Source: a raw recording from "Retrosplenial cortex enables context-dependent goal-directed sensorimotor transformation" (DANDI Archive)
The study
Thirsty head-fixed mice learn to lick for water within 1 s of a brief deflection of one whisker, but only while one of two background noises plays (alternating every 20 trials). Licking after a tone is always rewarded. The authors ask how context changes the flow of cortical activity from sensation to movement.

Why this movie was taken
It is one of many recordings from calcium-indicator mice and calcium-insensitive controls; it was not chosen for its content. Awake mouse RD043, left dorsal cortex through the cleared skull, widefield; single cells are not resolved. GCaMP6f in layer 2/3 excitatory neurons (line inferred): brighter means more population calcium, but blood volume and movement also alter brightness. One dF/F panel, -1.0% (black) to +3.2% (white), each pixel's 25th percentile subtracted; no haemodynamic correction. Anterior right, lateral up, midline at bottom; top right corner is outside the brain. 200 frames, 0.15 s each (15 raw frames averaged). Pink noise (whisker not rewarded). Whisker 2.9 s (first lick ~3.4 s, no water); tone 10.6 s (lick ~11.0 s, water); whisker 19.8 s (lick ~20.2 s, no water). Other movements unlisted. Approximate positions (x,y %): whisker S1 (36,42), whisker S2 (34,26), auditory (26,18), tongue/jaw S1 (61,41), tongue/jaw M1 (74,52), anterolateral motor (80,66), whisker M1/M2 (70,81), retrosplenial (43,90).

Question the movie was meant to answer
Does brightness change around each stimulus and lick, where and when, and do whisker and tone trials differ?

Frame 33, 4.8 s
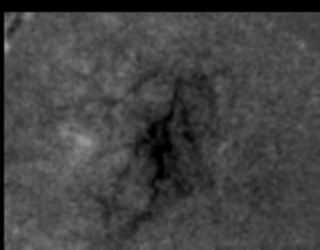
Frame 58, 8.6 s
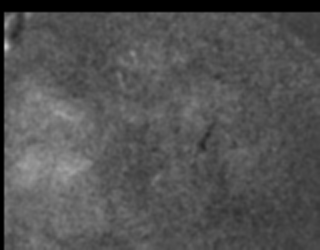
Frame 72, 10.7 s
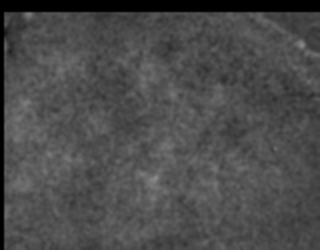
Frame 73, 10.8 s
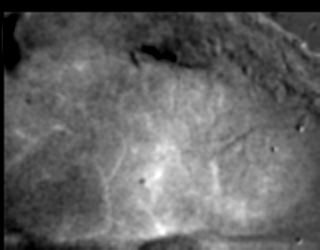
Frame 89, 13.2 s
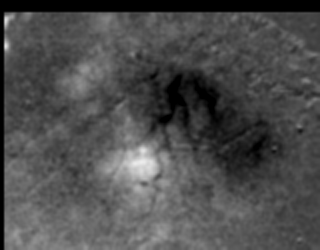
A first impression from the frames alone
A small posterior patch repeatedly lights up as or after the limb burst ends. Seen: a compact patch appears at nearly the same posterior site at 4.8 s, faintly at 14.0 s, at 17.6-18.8 s and at 21.1-21.3 s, each time as the preceding limb burst is fading or gone. Posterior patches at 25.5 and 28.1 s also follow limb events, though slightly elsewhere. Counterexamples: posterior cortex is low after the 1.2 s limb peak, and it is active at 7.2-9 s without a close limb burst. Inference: this could be an ordered limb-to-posterior sequence, such as visual reafference, parietal integration after a movement, or a shared return to quiet-state activity. The notes treat these as separate spontaneous events.

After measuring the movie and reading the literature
Posterior cortex patch recurs, not tied to limb bursts
A small spot at the back of one mouse's cortex brightens repeatedly in both half-minute recordings examined, but only two of its seven appearances in the main clip came just after a fall in limb-area activity, no more than chance would give.

What cannot be tested comes first: there is no limb video, blood channel or visual map, and each clip lasts 30 s. Cause and area are therefore untested, and a weak timing effect could be missed.

In one head-fixed mouse the first reader saw a small posterior patch light up as limb-area bursts ended. The patch is real, but only three of the six listed times hold at one site: 4.8, 17.6-17.9 and 21.15-21.3 s. There it stands 0.43 to 0.70% above its ring, against a maximum of 0.17 in the GFP clip, and at 4.8 and 21.15 s it brightens more than its surround. The 14.0 s event is not above noise at the site; those at 18.75, 25.5 and 28.1 s lie elsewhere.

The same mouse's second clip aligns within a quarter pixel. The site shows seven events in each clip and none in the GFP clip, and the spot's shape returns there better than at 98% of control sites. This is modest evidence for a recurrent calcium domain in one mouse. Against it, the site is only at the 90th and 77th percentile of brain sites for event count, and weak shape matches also occur in GFP (rank p 0.03). It is one active place among many.

The limb-end sequence is not supported. Two of seven events fall just after a limb half-fall (p 0.56), and one of seven in the second clip (p 0.92). Nine offset-triggered definitions in the main clip give p 0.06 to 0.57. Two unlisted events, 3.9 and 11.55 s, occur at or near limb peaks, though the movement signal is also raised then.

Several results point the other way. Four of seven main-clip events lie within 0.45 s of a limb fall in either direction (p 0.08). Limb-to-patch contrast correlation is about 0.55 at 0.15-0.6 s, beyond all circular shifts, yet it is 0.49 at zero lag, is not unusual among pixels and is absent in the second clip. After removing brain-mean brightness the main clip shows nothing (p 0.85), RD039 shows a lagged correlation (r 0.34, p below 0.01), and so does GFP (p 0.04), so this test is not specific to calcium. GFP contrast also rises after limb-site offsets in two of nine tests, and published GFP signals change with behaviour.

Frame averaging and percentile subtraction could not make a fixed spot; the short excerpt could make a chance order look lawful. The source paper passages I read analyse stimulus-aligned averages and pre-stimulus correlations, without these patches. The nearest opened work already describes spontaneous cortical motifs and posture-related parietal activity. Little is left as new.

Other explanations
1. Ordered limb-to-posterior sequence (reafference or parietal integration), about 10%. For: 4.8, 17.55 and 21.15 s lie within 0.5 s of limb half-falls at 4.35, 17.55 and 21.15 s; main-clip contrast correlation; RD039 lagged correlation. Against: 2 of 7 events and 2 of 7 falls in order; RD043b events at 6.3 and 26.85 s with no limb burst in the prior 1.5 s; offset tests not significant in 5 of 5 GCaMP clips.
2. Contrast exaggerated by blood inflow, about 12% as the main cause, and probably contributing at 4.8 and 14.0 s. For: vessel-shaped darkening next to the patch; GFP local contrast slightly raised after limb-site offsets (p 0.01 in two of nine tests); GFP shape match rank p 0.03 with four frames above 0.6, so pattern shape alone does not prove calcium. Against: absolute rises; GFP maximum 0.17 against 0.70; no GFP event above the blob threshold. One GFP animal only.
3. Movement or image shift, about 3%. Corner movement signal is quiet at 4.8, 17.55 and 21.15 s but present at 3.9, 11.55 and 19.95 s, so those three unlisted events are less secure.
4. Whisking- or gaze-driven activity, about 5%: untestable, no video.

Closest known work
Nearest: PMC5328594 (opened), spontaneous mesoscale cortical motifs in awake and anaesthetised mice, with limb twitches and haemodynamics discussed. Same: recurrent spontaneous local patterns. Differs: spike-triggered averages. Left as new: only the particular site in one mouse, which is not a new kind of result.
PMC13537763 (opened): area A in medial parietal cortex represents posture and shares fluctuations with S1. Same: a posterior area that could carry body information. Differs: no burst-end test in the passages read.
PMC12436497 (opened): a region posterior to S1 (rostrolateral area) responds to whiskers and vision. Same: plausible location. Differs: evoked mapping; its spontaneous-activity question is developmental.
PMC11136495 (opened): walking- and whisking-related activity across cortex. Differs: no posterior offset spot in the passages read.
PMC12119086 (opened): GFP signals change with locomotion and visual stimuli, a caution for uncorrected data.

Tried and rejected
Offset-triggered averages, three prominences by three windows, six movies. Limb and patch ROI shifts: the main-clip correlation persists with a seed at (190,110) outside the limb area, and fades at patch (60,150). Blob counting: the first RD055 total was inflated by an image-edge stripe, masked in a check. Uniform blob expectation replaced by comparison with 3,000 brain sites, which lowered the site's distinction. Template match across clips. Movement proxy. First peak search was captured by the border and restricted.
Processing: averaging 15 raw frames (0.15 s) blurs onset order but cannot create spots at a fixed place; subtracting each pixel's 25th percentile shifts offsets, not timing; the spatial smoothing is far smaller than the spot. The 30 s excerpt leaves only 7 events and 7 limb falls, so a weak timing effect could be missed and a chance one made to look ordered.

